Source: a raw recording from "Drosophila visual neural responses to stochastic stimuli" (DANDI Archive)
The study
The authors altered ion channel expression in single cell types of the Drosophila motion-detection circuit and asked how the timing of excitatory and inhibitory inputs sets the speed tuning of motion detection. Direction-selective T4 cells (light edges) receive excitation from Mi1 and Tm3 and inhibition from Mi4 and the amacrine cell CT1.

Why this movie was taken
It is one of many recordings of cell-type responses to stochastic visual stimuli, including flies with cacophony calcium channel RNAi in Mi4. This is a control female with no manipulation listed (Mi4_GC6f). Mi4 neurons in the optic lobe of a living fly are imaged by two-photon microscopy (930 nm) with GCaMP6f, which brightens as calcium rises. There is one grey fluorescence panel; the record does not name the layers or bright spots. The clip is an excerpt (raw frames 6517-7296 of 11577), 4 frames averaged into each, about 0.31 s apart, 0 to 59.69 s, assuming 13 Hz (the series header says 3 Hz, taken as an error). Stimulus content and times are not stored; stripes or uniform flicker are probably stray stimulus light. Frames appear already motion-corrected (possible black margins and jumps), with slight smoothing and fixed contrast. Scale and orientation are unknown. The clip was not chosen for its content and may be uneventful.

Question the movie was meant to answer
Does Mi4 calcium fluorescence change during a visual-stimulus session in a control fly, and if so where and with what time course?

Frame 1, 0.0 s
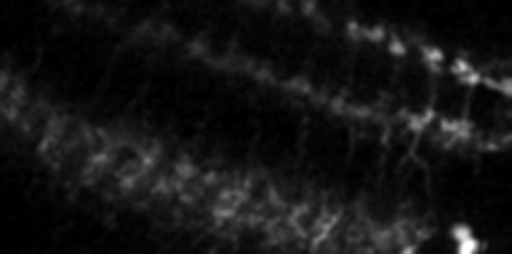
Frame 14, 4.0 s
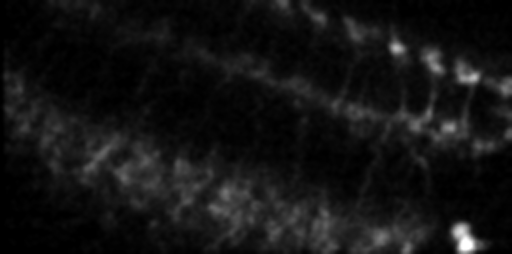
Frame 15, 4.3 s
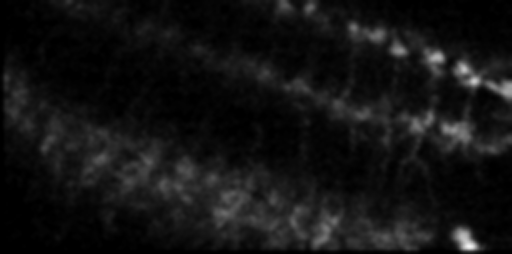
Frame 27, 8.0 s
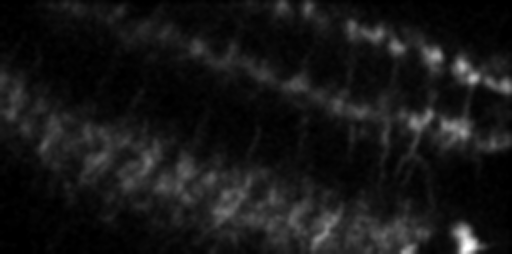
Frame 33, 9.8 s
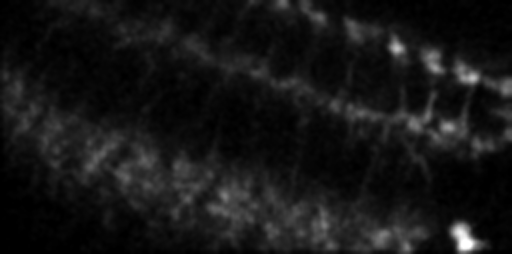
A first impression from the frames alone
The edge swelling waxes and wanes roughly opposite to the far arbors, suggesting a slow sway of the brain on the same cycle. In the close-ups the outermost structure is a wide bulb near 0-3, 15, 22-24, 34 and 54-56 s, when the far arbors are dim. It is narrow or cut off near 8, 10.5-11.7, 27-29, 39-41 and 49-50 s, when they are bright or just past a peak. A margin opens at that edge near 11.7 and 49.8 s. The simplest reading is that more or less of a swelling enters the view as the brain sways sideways, which motion correction then hides. That makes a slow mechanical cycle a stronger rival for the far-arbor rhythm than the brief excursions, or a partner sharing its cause. Real opposite-phase calcium in that swelling is a less likely alternative. The match is incomplete: the bulb is narrow at the 44 s low, wide at 37.2 s during a rise, and wide at 59.7 s while the far arbors are bright. This is judged by eye from selected frames.

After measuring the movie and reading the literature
Brain sway crops edge swelling; arbor link unproven
In one fly, a swelling at the edge of the picture changes width largely because the brain shifts and motion correction crops that edge, while a link between this shifting and a ten-second brightening of distant nerve branches is only suggestive.

Mi4 neurons have arbors in several medulla layers. In this one control fly, middle-band arbors far from the bright swellings wax and wane about every ten seconds. The first reader saw a swelling at the frame edge look wide when those arbors were dim and narrow when they were bright, and suggested that the brain sways on the same cycle.

What could not be tested comes first. There is no structural channel, depth stack, behaviour record, stimulus timing or stored registration shift, so the cause of the rhythm and of the sway is inferred.

The edge change is real and its width is largely cropping by motion correction. A black margin opens around 11-13 and 50-51 s, width follows margin depth at r=-0.71, and with margin removed width is unrelated to the arbors (r=0.03). The swelling is narrower than at both neighbouring troughs at only 2 of 5 arbor peaks. Its peak brightness is lower at 4 of 5, and after margin, shifts and plane similarity are removed a weak inverse relation remains (r=-0.29). At 26-30 s it dims without extra margin. Cropping therefore does not explain everything, and a depth change or opposite calcium stays possible.

Sideways shift, estimated from border loss, has a peak near 9.8 s with 20% of its power in the band. It follows the arbors by 2.2 s with opposite sign (r=-0.56, p=0.043, uncorrected over traces), in both halves. This is about a quarter cycle rather than antiphase. The reader's own refuter, no ten-second power and no relation, is not met. But the relation appears in 0 of 5 other movies, and a multi-lag model is within its null (p=0.20).

Does movement make the rhythm? Probably not by in-plane shift: at zero lag it explains 11% of variance and leaves 97% of the ten-second power. Nine deep-excursion frames change far brightness by +2 to -16%, while the rhythm is about 2.2-2.6-fold in the far band and 1.05-fold near the bright swellings. Against this, far fine structure differs between bright and dim frames and a far-patch vertical residual relates to brightness at r=0.27, so slow tilt is not excluded.

A shared cause is possible: an excursion follows 5 of 6 troughs within 2 s (latency p=0.046). Yet 2 of 10 excursions precede a fall, and 3 of the 4 other movies with several excursions show nothing similar.

The source paper could not be read. The nearest opened work, PMC9651947, already treats residual brain motion as a rival and checks it with a structural channel. What remains is a caution about edge structures, with little new biology.

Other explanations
Slow tilt or depth change larger at the far end making the rhythm (~20%): FOR, gradient across the field, far structure differs, vertical residual r=0.27, and the edge swelling dims while far arbors brighten at 4 of 5 peaks. AGAINST, deep excursions change far brightness by at most 16%, overall plane similarity is unrelated (r=0.13, p=0.33), instantaneous regressors leave the rhythm.
Real opposite-phase calcium in the edge swelling (~10%): FOR, residual r=-0.29 and the 26-30 s dimming without extra margin. AGAINST, r=-0.09 in low-margin frames, and 0.274 vs 0.286 in margin-free in-plane bright and dim frames (17 and 20).
Shift-arbor lag is coincidence of two slow signals (~45%): FOR, 5-6 cycles, uncorrected p=0.02-0.04, 0 of 5 other movies, multi-lag regression R2 0.57 within its null (95th percentile 0.63, p=0.20). AGAINST, same lag in both halves; an excursion within 2 s after 5 of 6 troughs; mean latency 1.28 s vs 3.50 expected, p=0.046.
Periodic stimulus driving both: open; troughs fit a 10.2 s clock with 0.6 s scatter, stimulus times not stored.
Stray light: unlikely; background-subtracted, localised to arbors.

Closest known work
Nearest opened: PMC9651947 (passages), Drosophila visual projection neurons. Same: residual brain motion is treated as a rival to shared fluorescence changes, checked with a red structural channel; walking-linked gain changes are reported. Differs: optic glomeruli, no cropped edge swelling, no ~10 s sway, not Mi4.
PMC12214772 (passages): translation, rotation and deformation of the brain confound calcium fluorescence; ratiometric correction in larvae. Same artefact class, different preparation.
PMC12648594 and PMC6305597: title and abstract only. PMC5776785: tried from memory as the behavioural-state paper, not in the open collection, untested.
Left as new: only the uncorrected, single-movie lag between sway and Mi4 arbor brightness.

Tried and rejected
Zero-lag shift regression: rhythm survives. Shift at a single 2.5 s lag: R2 0.28, none of 500 surrogates as high, 57% of band power left, but the lag was chosen after seeing the data; a multi-lag fit leaves 19% of band power yet is within its null. Synthetic blanking of 6 edge columns lowers width only from 14.45 to 13.18 but peak from 0.51 to 0.04, so width is an insensitive measure and peak the better one. other2 band subregions: unusable background. Low-margin subset: far-arbor spread is kept (0.0131 of 0.0138), so it is not a range restriction.
Processing: excerpting leaves only 5-6 cycles; averaging 4 frames blurs partial margins and mixes positions; 1 px smoothing softens the edge; motion correction itself produces the cropping. None of these easily makes a two-fold local brightness cycle. Border loss is only a proxy for the true shifts.

